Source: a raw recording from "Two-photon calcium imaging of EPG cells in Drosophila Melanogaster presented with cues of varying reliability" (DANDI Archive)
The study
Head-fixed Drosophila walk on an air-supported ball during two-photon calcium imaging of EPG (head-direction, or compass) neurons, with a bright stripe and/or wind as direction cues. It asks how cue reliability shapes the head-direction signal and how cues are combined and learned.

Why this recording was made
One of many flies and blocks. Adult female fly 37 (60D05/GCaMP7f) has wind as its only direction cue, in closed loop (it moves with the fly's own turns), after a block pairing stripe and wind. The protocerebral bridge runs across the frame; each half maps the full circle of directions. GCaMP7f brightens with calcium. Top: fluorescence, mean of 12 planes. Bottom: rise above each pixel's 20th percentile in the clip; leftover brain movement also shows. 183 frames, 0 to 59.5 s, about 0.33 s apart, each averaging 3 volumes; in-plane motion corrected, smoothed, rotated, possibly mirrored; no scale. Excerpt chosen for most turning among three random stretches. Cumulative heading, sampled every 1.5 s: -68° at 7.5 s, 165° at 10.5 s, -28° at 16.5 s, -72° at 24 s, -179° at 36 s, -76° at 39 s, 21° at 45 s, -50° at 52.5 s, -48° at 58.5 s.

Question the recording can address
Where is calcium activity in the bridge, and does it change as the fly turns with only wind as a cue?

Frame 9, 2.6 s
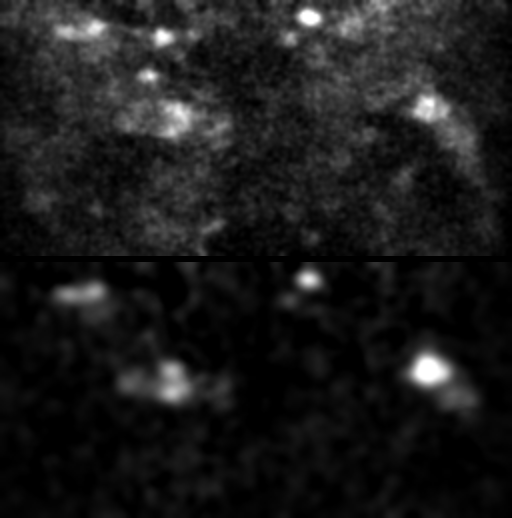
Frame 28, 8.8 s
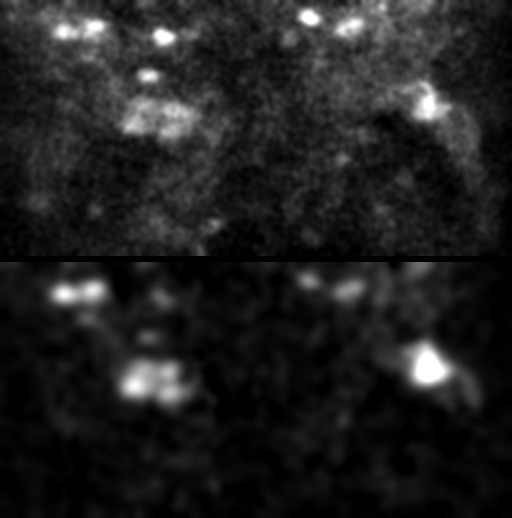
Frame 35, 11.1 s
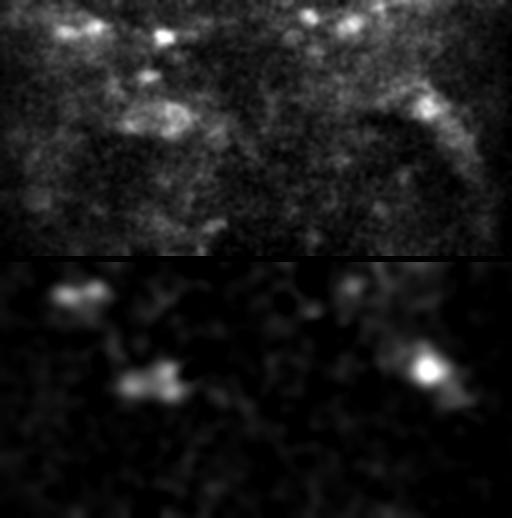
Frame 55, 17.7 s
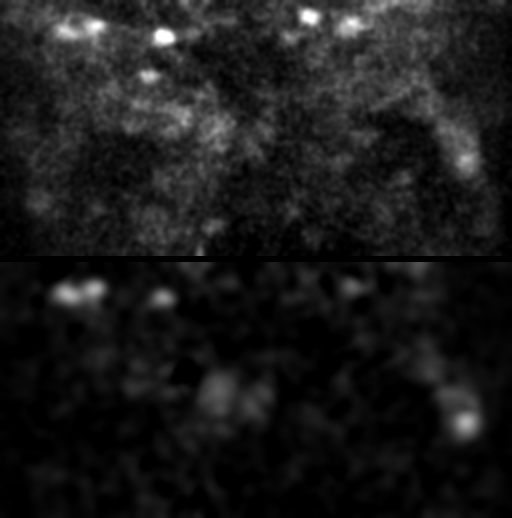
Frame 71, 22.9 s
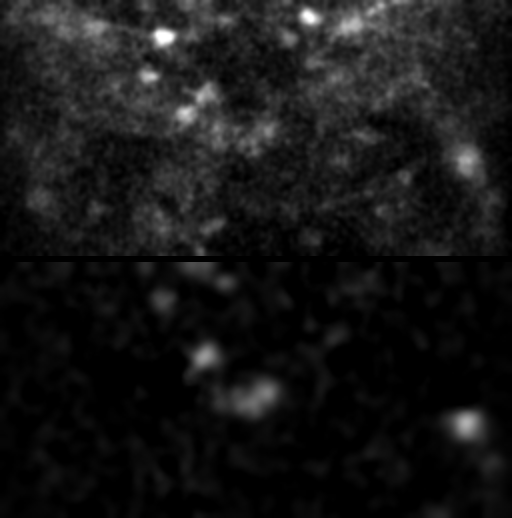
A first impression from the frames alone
The bump sits through a 233° turn and most of the return, then jumps about two glomeruli once the turn is nearly over. Frames: calcium stays in nearly the same glomeruli from 8.8 to 17.0 s while heading goes -68° to 165° to -28°. Both copies then move the same way by 17.7-18.3 s, when heading changes by only about 31°. The old site goes dark within about a second, so indicator decay was not holding it. Established: an integrating compass should move about one glomerulus per 45°. Inference: weak turning input may fail to push the bump past a local barrier, with a late reset by wind. Another possibility is ball rotation that the compass did not treat as a turn, such as slip or a struggle.

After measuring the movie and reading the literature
Compass signal ignores one big out-and-back turn
In one minute from one fly with wind as its only direction cue, the compass signal hardly moved while the ball record showed a turn of about 230 degrees and most of the return, then moved about as much as the last 100 degrees of turning required, and why the turn was ignored could not be tested.

What could not be tested comes first: heading is known only every 1.5 s, and the files hold no walking speed, nozzle position or fly video. The cause of this event is therefore open.

Compass (EPG) neurons form a bump that should move about one bridge glomerulus per 45 degrees turned. The first reader saw it stay put through a 233 degree turn and most of the return, then jump about two glomeruli. I decoded its position from both halves of the bridge (coherence 0.97).

The hold is seen, once. For +233 degrees of recorded turning the bump moved +26, and for -189 degrees of return, -14. A shorter excursion at 33-39 s was also missed. Of 7 large turns in this movie 2 were followed with a gain above 0.5; 5 were not. Image shift was at most 0.4 px and the old site faded in about 1.3 s, so drift or decay is unlikely. Averaging 12 planes and 3 volumes could blur a passage shorter than a second, but not a bump that sits still for several seconds. Choosing the stretch with most turning favours extreme or spurious rotations, including slips.

The move at 17 s looks largely like tracking. From 15 to 18 s heading changed by -102 degrees and the bump by -104, and 4 of 4 bump switches accompany heading crossing about -40 degrees. Two measurements go against this. Five of 9 such crossings gave no switch, and the offset before the excursion differs by about 56 degrees from that after it. The move did not restore the old state, so a reset or offset change remains possible.

Why the excursion was missed is untested. Limited or weak wind tracking, and ball slip, struggle or mis-tracking, both remain. Bump brightness rises during the outward and return movements, which suggests real movement but not against a struggle. A barrier to weak input is doubtful, since such models fail at low speed and the missed turns include the fastest. A front-back wind ambiguity fits no better than limiting the range.

None of 5 other movies shows such a hold, though few had large turns: followed 2 of 2 (fly 38, wind), 1 of 1 at gain 0.51 (fly 31, wind), 4 of 4 (fly 37, stripe) and 0 of 1 (fly 30, wind).

The source paper, the nearest I opened, reports that wind accuracy differs between flies and falls on return to one cue; I found no such event in the passages read. Drift and offset shifts without vision are known. What is new is one described event in one fly.

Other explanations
1. First reader: weak turning input fails to cross a barrier, then a late wind reset. The reset half is not excluded: for it, the offset changed by about 56 deg between before and after, and the new offset lasts. Against, the move also equals the last 102 deg of turning. The barrier half is doubtful: missed turns include the fastest (159 deg in 1.5 s), and barrier models fail at low speed (PMC9286743); but one missed turn was slow on average (103 deg in 3 s, gain 0.15) and speed within samples is unknown. By design wind moved with recorded heading, so it too stood displaced through the plateau; nozzle position was not checked. About 20% for a reset component, 5% for the barrier.

2. Ball slip, struggle or FicTrac error. For: outward and return ignored alike; heading returns near its start. Against: brightness suggests movement; return spread over about 4 s. If all of it were ignored the bump should have ended where it was at -68 deg; it ended about 65-70 deg away, so at least part of the return was registered. Untestable here. About 40% for the hold.

3. Front-back wind ambiguity: folded map 0.846 versus 0.674, but clipping gives 0.871 and folding does not help in the 3 other wind movies (0.877 vs 0.872; 0.728 vs 0.766; 0.476 vs 0.476). About 5%.

4. Bump speed limit: fly 38 followed 163 deg in 1.5 s, but peak speeds are unknown. About 5%.

5. Indicator decay or image movement: disfavoured; old site faded in about 1.3 s, shifts at most 0.4 px.

6. Glomeruli outside the imaged planes: unlikely; this fly's stripe block lights them.

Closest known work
Nearest: PMC12321575 (opened), the same data; same: imperfect, fly-dependent tracking with wind, and offsets that change; differs: summary statistics, no such event in the passages read. What is left as new is one described event, cause unknown.
PMC5440168 (opened): EPG bump follows turning in darkness with drift and larger low-frequency offset shifts; differs: no wind, no ignored out-and-back turn in the passages read.
PMC9286743 (opened): model whose bump fails at very small speeds because of barriers between discrete attractors, and above a velocity limit; it is the mechanism the first reader invoked; differs: a model, and the missed turns here include fast ones.
PMC13450861, PMC10060160 (not opened): related only from search abstracts.

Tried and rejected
Withdrawn from my first draft: that the offset returned to its old value and so no reset was needed (a check shows about 56 deg difference), and that all comparable turns were followed (2 of 7). Folded heading map: no better than clipping and no gain in other flies. Image drift, saturation, repeated frames: none of concern. Indicator decay: old site fades in about 1.3 s. Missing glomeruli: this fly's stripe movie shows them. Lag alone: shifting heading from -1.5 to +3 s never raises the bump-heading correlation above about 0.69, and the 56 deg offset difference holds at lags 0, 0.5 and 1 s (54-56 deg). Antennal wind-coding searches (20, 27, 29) did not settle the front-back question. Positive control: the decoder recovers full rotations in flies 31 and 41 and the 160 deg turn in fly 38.

